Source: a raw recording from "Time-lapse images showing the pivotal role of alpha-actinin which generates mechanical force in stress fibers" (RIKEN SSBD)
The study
The authors compare mouse C2C12 myoblasts expressing an shRNA against all four isoforms of the actin crosslinker alpha-actinin (a knockdown, not a knockout) with cells expressing a non-targeting shRNA. The dataset holds confocal time-lapse of stress fibers, FRAP of GFP-actin, and 4-hour phase-contrast migration movies on fibronectin-coated glass or 2.3 kPa polyacrylamide gel.

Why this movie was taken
It is one of several recordings of the control condition on soft gel in a single-cell migration assay, apparently collected for comparison with knockdown cells and with glass. Live control cells were seeded sparsely on a fibronectin-coated 2.3 kPa gel and grown overnight. Grey is phase contrast (Nikon BioStation IM, 37 C, 5% CO2); there is no fluorescence. Single panel, 0.441 µm per pixel, field 353 x 265 µm; 25 frames, 10 min apart, 0 to 240 min. No stimulus or drug is recorded. Seven focal planes 2 µm apart were taken per time point; the single sharpest plane overall is shown throughout. Contrast is fixed, so bright halos can clip; drift and background are uncorrected. Whole-field brightness changes are probably instrumental, and stationary blurred rings or shading are probably optical or out-of-focus material (both inferred).

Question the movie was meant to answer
How do the shape and position of individual control cells on a soft gel behave over 4 hours, if they change at all?

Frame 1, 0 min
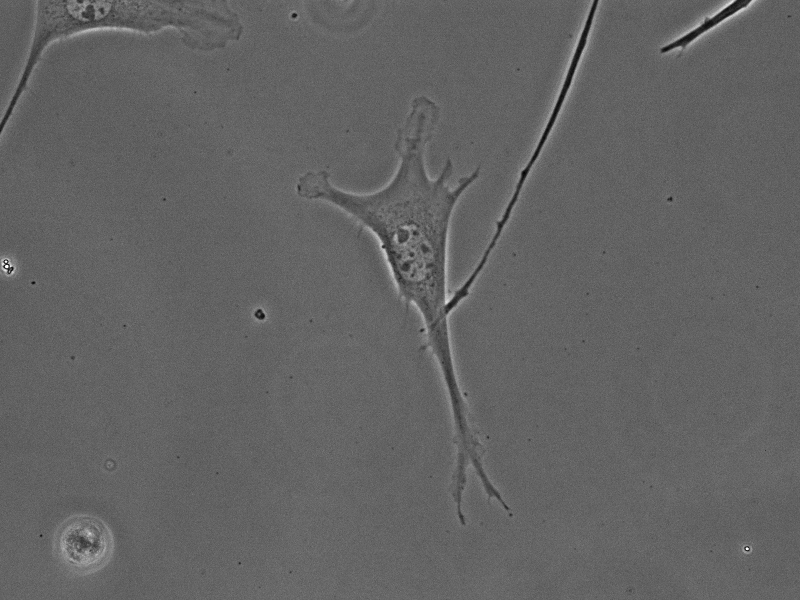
The control myoblast at the centre is spread and well anchored, but it has several competing protrusions and no single committed front. C2C12 cells retain all their alpha-actinin here, so they should be able to crosslink actin into contractile bundles. In crawling cells generally, actin polymerisation pushes thin lamellipodia forward, integrins grip fibronectin, and myosin II pulls on the adhesions and retracts the rear. A 2.3 kPa gel yields under that pull, which usually means smaller adhesions and fewer thick stress fibers. The movie asks whether such a cell moves or reshapes over 4 hours.

Two arms of the cell body end in thin, ruffled fans, probably lamellipodia, beside two shorter spikes. The concave edges between them suggest a cortex under tension between adhesive points. Opposite, a long tail forks into two tapered tips that probably still hold the gel, giving the cell a span of nearly 190 µm. The nucleus, with its dark nucleoli, is flattened and in interphase.

A thin process from a neighbour outside the field reaches the base of the tail, so contact may influence this cell. Another neighbour has a broad lamella and a narrow tail, while a rounded, granular cell is unspread, perhaps dying or poorly attached. Direction of travel cannot be judged yet.

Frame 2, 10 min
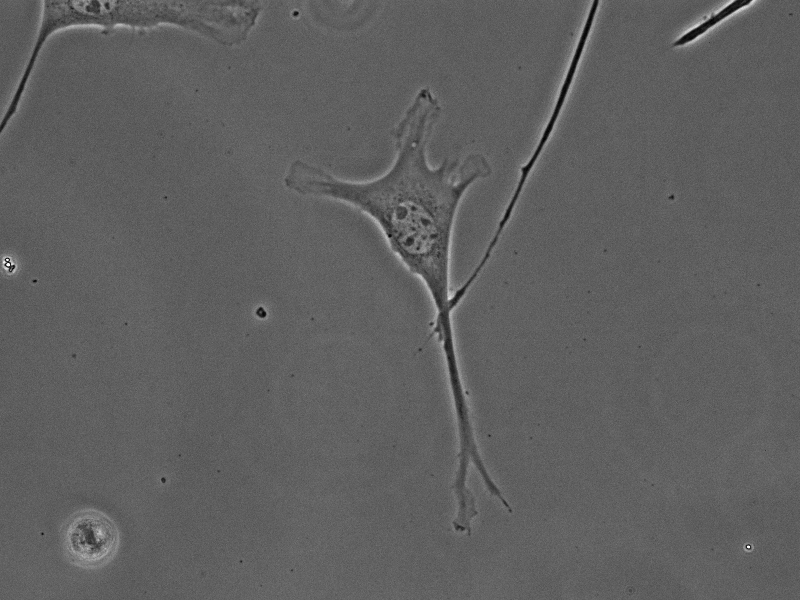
The control myoblast is now polarised in its movement: the three-armed end acts as the front and the forked end as the rear. Its nucleus and cell body have shifted about 10 µm toward the arms, far more than the slight field drift. Both large arms have extended by several micrometres, and one spike has broadened into a thin fan, suggesting that actin polymerisation has filled it out into a lamellipodium. The front is still split three ways.

The rear has not let go. One tail tip stays in place, while the other widens into a small ruffled pad and reaches about 4 µm further back, so the rear protrudes a little as well as holding. The back of the body narrows into the tail. The cell therefore lengthens as it advances, probably because front adhesions support myosin-driven pulling faster than rear adhesions release.

The neighbour's process still meets the tail; fine spikes on the far side suggest it may cross the tail rather than end there. The broad neighbour's lamella has also advanced. The rounded cell remains unspread.

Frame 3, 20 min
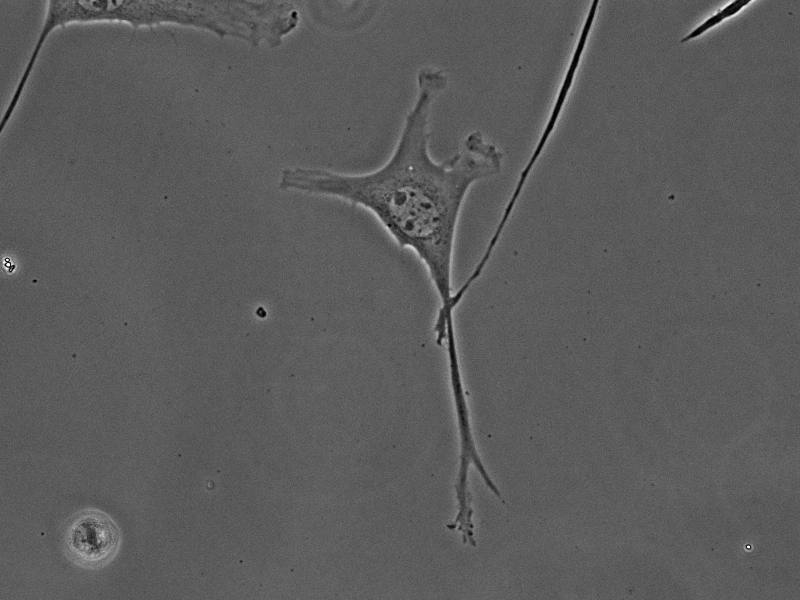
The control myoblast keeps crawling toward its armed end while its arms compete for the front. The nucleus and body advance another 7 µm or so against stationary debris, slightly less than in the previous interval. The forward arm extends by about 9 µm but loses its flanking veil, leaving a narrow stalk tipped with a small fan. The arm nearest the neighbour's process broadens into a ruffled lamella, while the opposite arm barely advances. Protrusive actin assembly is probably shifting between sites; dark, folded edges suggest that some lamellipodium lifts without gripping.

The two rear tips now behave differently. The thin one shortens by several micrometres, consistent with adhesion release, while the other frays and creeps slightly backward, so the rear remains anchored.

The neighbour's process does cross the tail: its tip has thickened into a small ruffled foot on the far side. The broad neighbour's lamella advances about 18 µm, outpacing the central cell.

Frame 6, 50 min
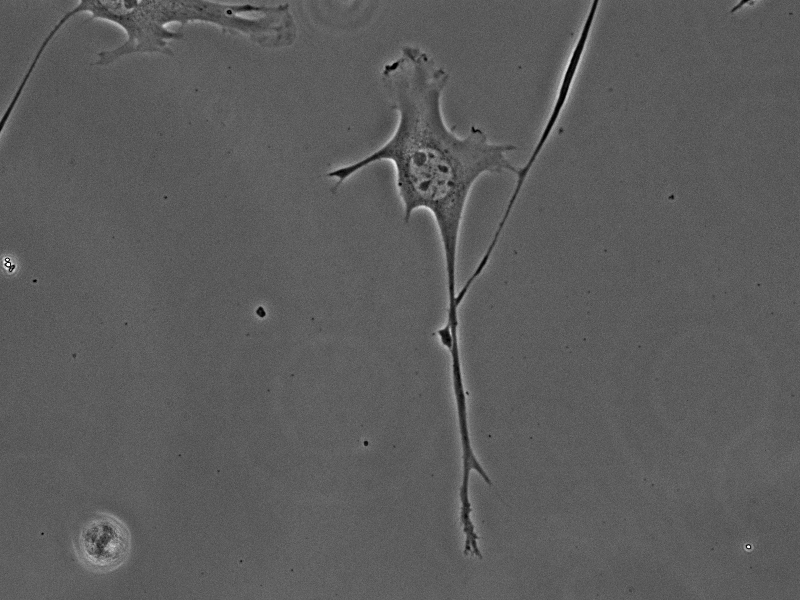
The control myoblast is resolving its competing fronts: the forward arm takes over while the arm farthest from the neighbour's process collapses. The forward arm's narrow stalk rebuilds into a fan more than 20 µm wide and its edge gains about 9 µm, so the earlier loss of its veil was temporary. The losing arm first narrows, with its tip still holding, then shortens by about 24 µm between 40 and 50 min. That abrupt recoil suggests adhesion failure under stored contractile tension. The nucleus advances about 18 µm overall, perhaps fastest in that last step, as the opposing pull is lost.

The third arm touches the neighbour's process by 50 min, where the process bends slightly, hinting at attachment. The process's foot across the tail has compacted.

The rear still holds: its thin tip shortens further, leaving a faint probable retraction fibre, while the main tip creeps backward. The cell now spans about 225 µm. The broad neighbour's front stalls as it grows a side lamella; the rounded cell shifts without spreading.

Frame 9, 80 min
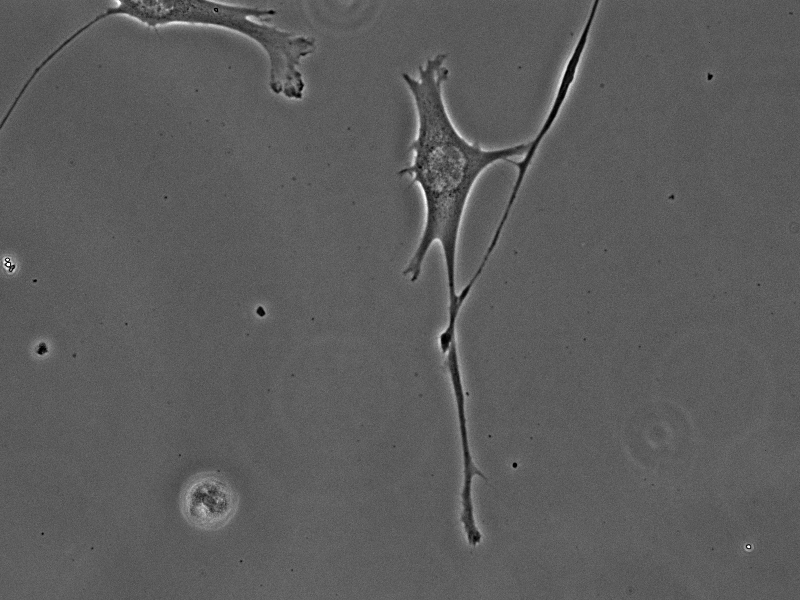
The control myoblast stops advancing and remodels into a slimmer, spindle-like body. The losing arm vanishes within 10 min, its tip coming in by about 30 µm, which fits release under contractile tension. The forward arm narrows into short spikes without gaining ground, and the nucleus shifts only about 6 µm, mostly toward the neighbour's process. Meanwhile a spike beside the tail grows back toward the rear by about 25 µm, first as a thin ruffled fan, then a tapered arm, so the forward arm's dominance did not last.

The arm on the neighbour's process thins into a taut strand, suggesting that the contact bears tension. The main rear tip now compacts and moves forward by about 7 µm.

The nucleoli are still distinct at 70 min but fade by 80 min into a granular nucleus. Early prophase is the likeliest reading, because nucleoli disperse as chromosomes begin to condense. A focus change explains it poorly, since fine specks on the gel stay equally sharp, but no chromosomes are resolved.

The broad neighbour withdraws its side lamella and turns its front. The rounded cell glides about 50 µm unspread, probably drifting passively.

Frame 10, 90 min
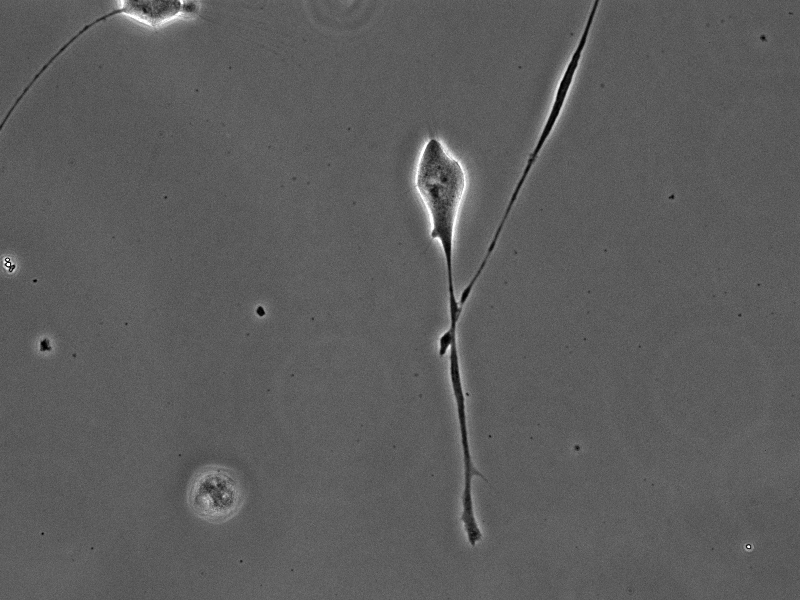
The control myoblast abruptly withdraws its whole front and keeps its tail: the forward arm comes in by about 36 µm, and the arm on the neighbour's process and the one growing rearward collapse too. The cell body thickens (its halo brightens) and trails fine probable retraction fibres. The main rear tip stays put, so adhesion is lost selectively, probably as cortical myosin contraction rises and front adhesions disassemble. The neighbour's process straightens where the arm let go, supporting the idea that the contact bore tension.

Mitotic rounding fits the earlier nucleolar fading and this retraction. The nucleus is now indistinct, with dark clumps, but no chromosome plate is visible.

The broad neighbour, however, withdraws its front by more than 50 µm in the same interval, also keeping its tail. Coincident division is possible, but a shared disturbance could explain both. Loose particles shift too, hinting at fluid motion, yet the thin process persists, so detachment is not general.

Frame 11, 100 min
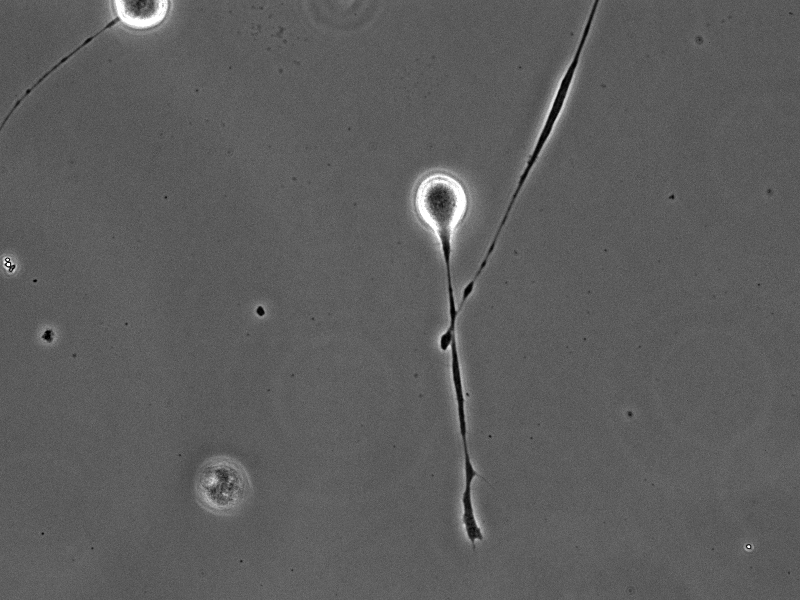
The control myoblast has rounded into a smooth body roughly 20 µm across (its halo blurs the edge) while staying tethered by its tail. Its front has come in by a further 17 µm or so, the remaining side spike is absorbed, and the strong halo shows a much taller body. This fits mitotic rounding, in which front adhesions disassemble while cortical myosin tension and internal pressure rise. The halo hides the chromosomes, so division is still unproven. The absence of blebs argues somewhat against apoptosis.

Rounding remains local to the cell body: the tail's end keeps its grip and its foot looks slightly broader. In some highly elongated mesenchymal-like cells, long processes persist through mitosis and the pre-mitotic shape carries over to the daughters (PMC7619237), so the tail may do more than anchor.

The broad neighbour rounds in the same interval and also keeps its tail. They may be sister cells dividing in near synchrony, but a shared contractile disturbance remains possible. The crossing process stays extended, although its swelling beside the tail compacts into a bead and the link beyond it thins.

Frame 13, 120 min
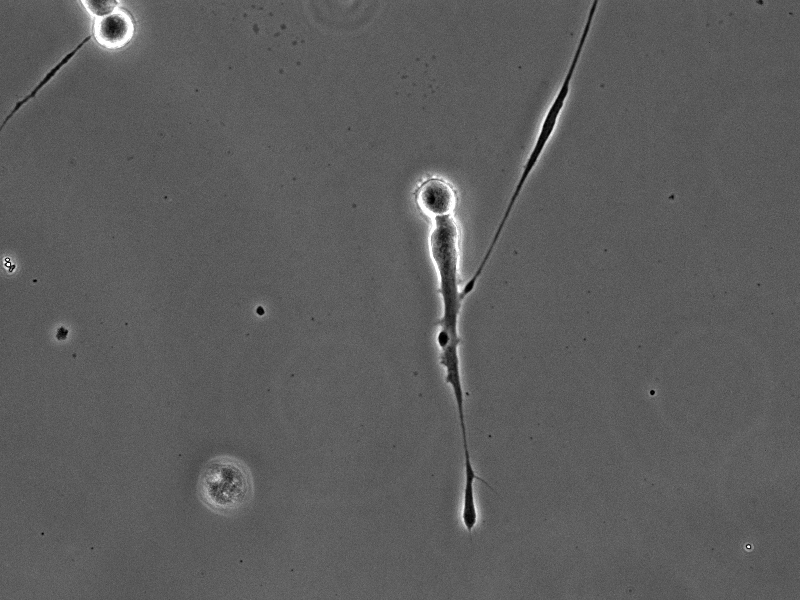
The control myoblast divides, which settles the earlier retraction and rounding as mitosis. By 110 min a furrow pinches the sphere into two lobes, each with a dark centre, presumably as an actomyosin ring contracts after the chromosomes separate. The furrow lies across the tail axis, so the spindle probably lay along it. Proliferating animal cells often divide along their interphase long axis; retained adhesions and retraction fibres may guide this, although cortical cues set by cell shape can do so without them (PMC7521479).

The daughters are unequal in shape. The one that inherits the tail loses its roundness within 10 min and elongates along it, and the tail thickens from about 4 to 7 µm, with small ruffles along its side. The existing anchor thus gives it a ready track for respreading. The other stays round, with tiny blebs or spikes at its free pole. Whether a thin bridge still joins them cannot be seen.

The broad neighbour also divides by 110 min, so near-synchronous mitosis explains both roundings better than a shared disturbance. The crossing process now seems to stop at the thickened tail, leaving its far foot as a bead; it may be severed or merely hidden.

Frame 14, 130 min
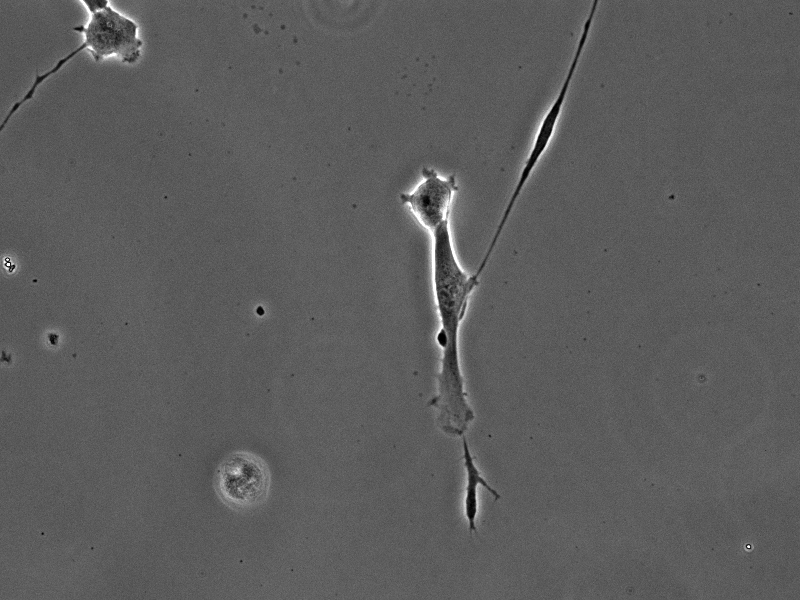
Both daughters leave mitosis and respread within 10 min, as expected when mitotic cortical tension falls and integrin adhesions and Rac-driven actin assembly return. The tail-inheriting daughter flattens and loses most of its halo. Its thickest region shifts about 20 µm along the tail, away from its sister, and it pushes a thin ruffled lamella, about 16 µm wide, over the track where the tail was a narrow strand. The mother's rear thus becomes this daughter's front.

The old anchor still grips beyond that lamella, joined by only a hair-thin link, and its side filament thickens into a short branch.

The other daughter turns from a sphere into a polygon, with small ruffled pads mainly at its free pole. The sisters therefore polarise in opposite directions, which probably stretches the narrow neck where they still touch; an intercellular bridge is possible but unresolved.

The tail daughter also bulges toward the neighbour's process at their contact, while the isolated bead stays put. The visible daughter of the broad neighbour respreads simultaneously, matching its mitotic timing.

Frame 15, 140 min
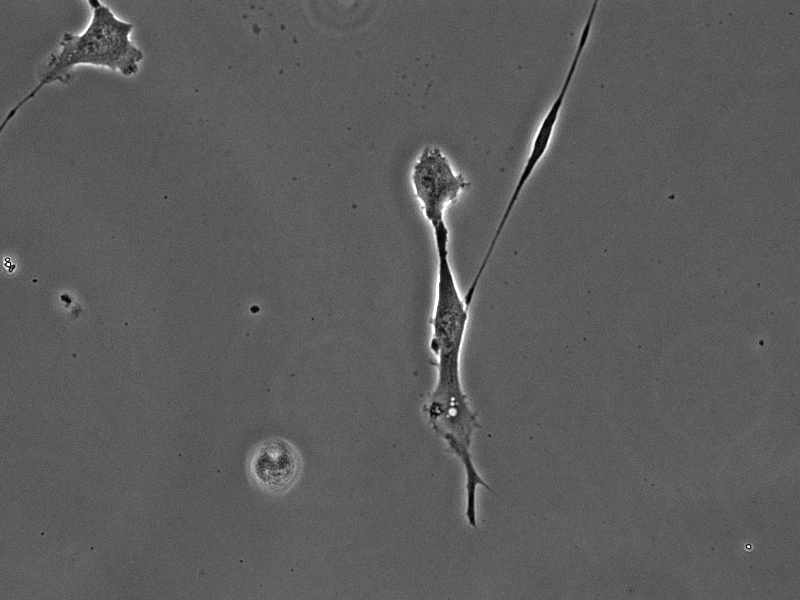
The daughters pull apart while both flatten, and this stretches what still connects them. Their cell bodies are now about 70 µm apart, up from roughly 40 µm, and the broad neck has become a strand only a few micrometres wide at its narrowest. Opposed crawling is probably putting this strand under tension. That need not speed the cut: in HeLa cells pulling on the bridge delays ESCRT-driven abscission (PMC9730121), whereas fibroblasts that have lost their midbody can rupture the bridge by traction (PMC5823655). No midbody or break is visible here.

The tail daughter does most of the travelling: its nuclear region advances about 18 µm. Its lamella overlaps the old anchor, replacing the hair-thin link with a thicker, folded bridge, so the anchor is being reincorporated. Round, phase-bright vesicles up to about 4 µm wide appear in this lamella, probably macropinosomes formed as ruffles close over medium.

The other daughter loses its polygon shape, spreads and advances its spiky free edge about 10 µm.

The neighbour's process stays attached and its contact moves about 13 µm with the tail daughter, consistent with cell–cell adhesion. The broad neighbour's daughter also flattens and ruffles; the rounded cell drifts, still unspread.

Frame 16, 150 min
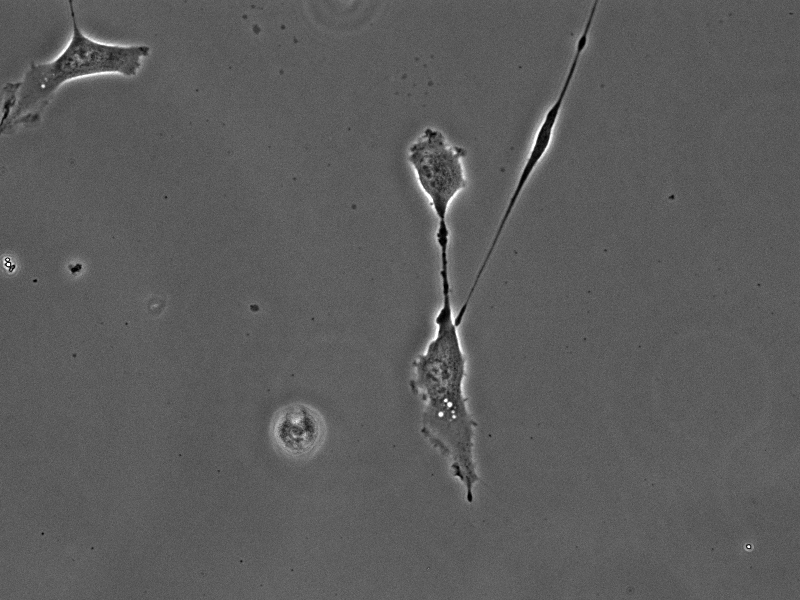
The two daughters keep crawling apart, and the link between them thins into a tether. Their cell bodies are now about 90 µm apart, joined by a beaded strand about 40 µm long and mostly 2–3 µm wide. This fits abscission still in progress: the beads may be cytoplasm gathering in a stretched tube, and no break or midbody can be identified.

The tail daughter again does most of the moving, its nucleus advancing about 22 µm. Its lamella fills the old track as the anchor finally gives way: the tip comes in by about 12 µm and its side branch disappears. The probable macropinosomes hold their position while the nucleus approaches them; the largest is replaced by several smaller ones, consistent with shrinkage or fission.

The neighbour's process remains attached, but its contact moves only about 9 µm and now sits at this daughter's rear.

The broad neighbour's daughter likewise converts its narrow tail into a ruffled lamella while its opposite link thins, suggesting that reuse of the tail is not unique to one division.

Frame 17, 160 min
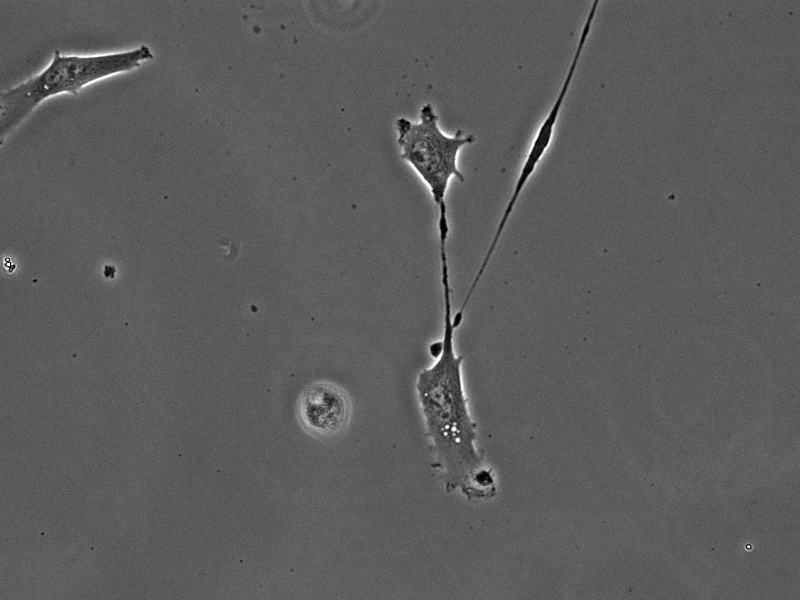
The daughters keep crawling apart and their tether stretches without breaking: it lengthens from about 40 to 60 µm as the nuclei separate to roughly 105 µm. It is thinner, with one swelling near the upper sister, so both cells are probably still pulling against an unfinished cut.

The tail daughter's nucleus advances about 12 µm, slower than before. Its lamella opens into a ruffled fan around the old anchor, now a compact clump inside the front, probably reabsorbed cytoplasm and membrane. The probable macropinosomes now travel forward with the nucleus and are more numerous and small.

The other daughter, with nucleoli now visible, pushes out several short, blunt arms and gains about 11 µm, but has no single front.

The neighbour's process no longer follows: its bulbous tip stays put against the tether while the daughter moves past, so their adhesion is probably weakening. A dark knob lies free beside this daughter's rear, within a few micrometres of where the process's isolated bead sat at 140 min, so it is probably that bead. It could not be told apart at 150 min, when a similar dark lump lay about 13 µm nearer the sister, against the daughter's rear.

The broad neighbour's daughter loses the thin process that led to its sister and elongates; a control recording of the adjoining field shows that link breaking in this interval. The rounded cell moves about as far as loose debris, supporting passive drift.

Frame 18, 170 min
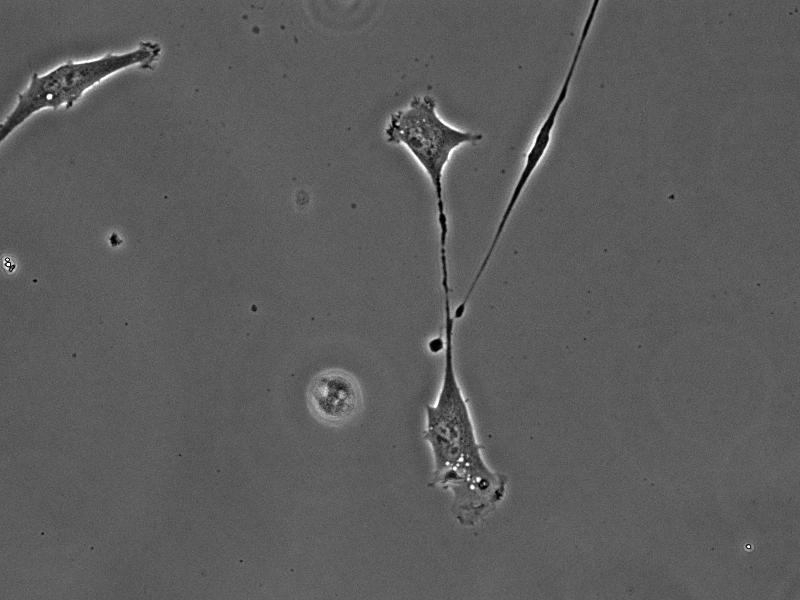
The daughters keep separating, but the new length now comes mainly from the tail daughter's rear. The nuclei are about 130 µm apart, yet the beaded tether remains near 60 µm. Its junction with the tail daughter stays almost still while that cell's nucleus advances about 18 µm, drawing the rear into a smooth, tapered tail. Front traction is probably stretching a poorly releasing rear. The beads look more separated, but no break shows, so abscission remains unproven.

The tail daughter's ruffled front gains about 11 µm past the old anchor clump; the probable macropinosomes move forward but disperse ahead of the nucleus.

Its sister consolidates several blunt arms into three, two ending in ruffled pads, and its nucleus advances only about 8 µm.

The neighbour's bulb withdraws slightly, leaving a fine probable thread. The dark knob keeps its place within about 2 µm as the daughter crawls away, so it is held to the gel or tether rather than carried along.

The broad neighbour's daughter reverses polarity: the lamella it had spread along its tail narrows back into a tapered rear, its nucleus turns back, and its opposite end now ruffles. A reused tail therefore does not fix the direction of travel.

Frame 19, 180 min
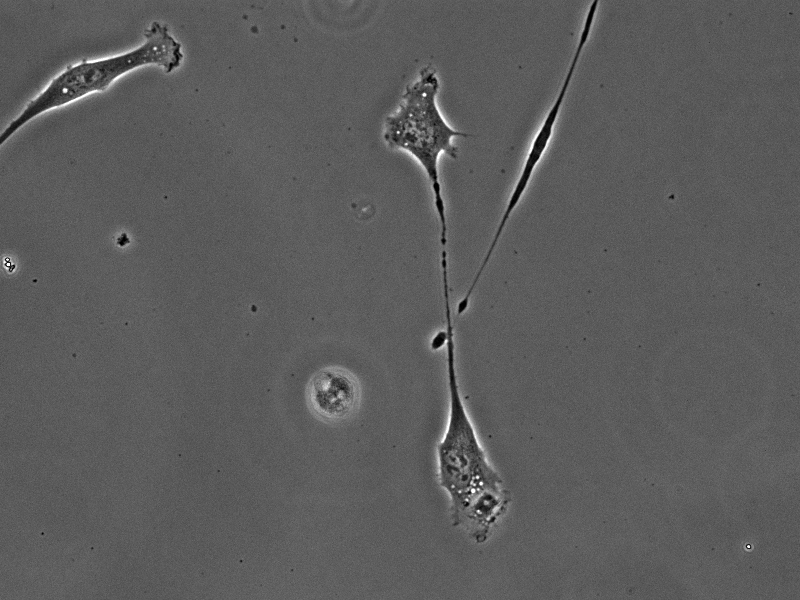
Both daughters keep crawling apart, and the tether between them has thinned to the point where it may be close to parting. Their nuclei are now about 150 µm apart. In mid-tether the strand has pinched into beads, with one gap of about 3 µm where no link can be seen; elsewhere it is still continuous. It stays straight with no recoil, so either a submicron thread spans the gap or the cut halves still adhere to the gel. Thicker beads have gathered beside the upper sister, probably cytoplasm draining back.

The tail daughter's nucleus advances about 13 µm, faster than its front edge (about 8 µm), which narrows as its ruffled fan condenses. The probable macropinosomes stay just ahead of the nucleus.

Its sister begins to choose a front: one arm extends about 14 µm, while the side arm withdraws to a thin probable retraction fibre.

The neighbour's process loses its fine thread and visible contact. The broad neighbour's daughter extends its front about 10 µm as its ruffled lamella widens.

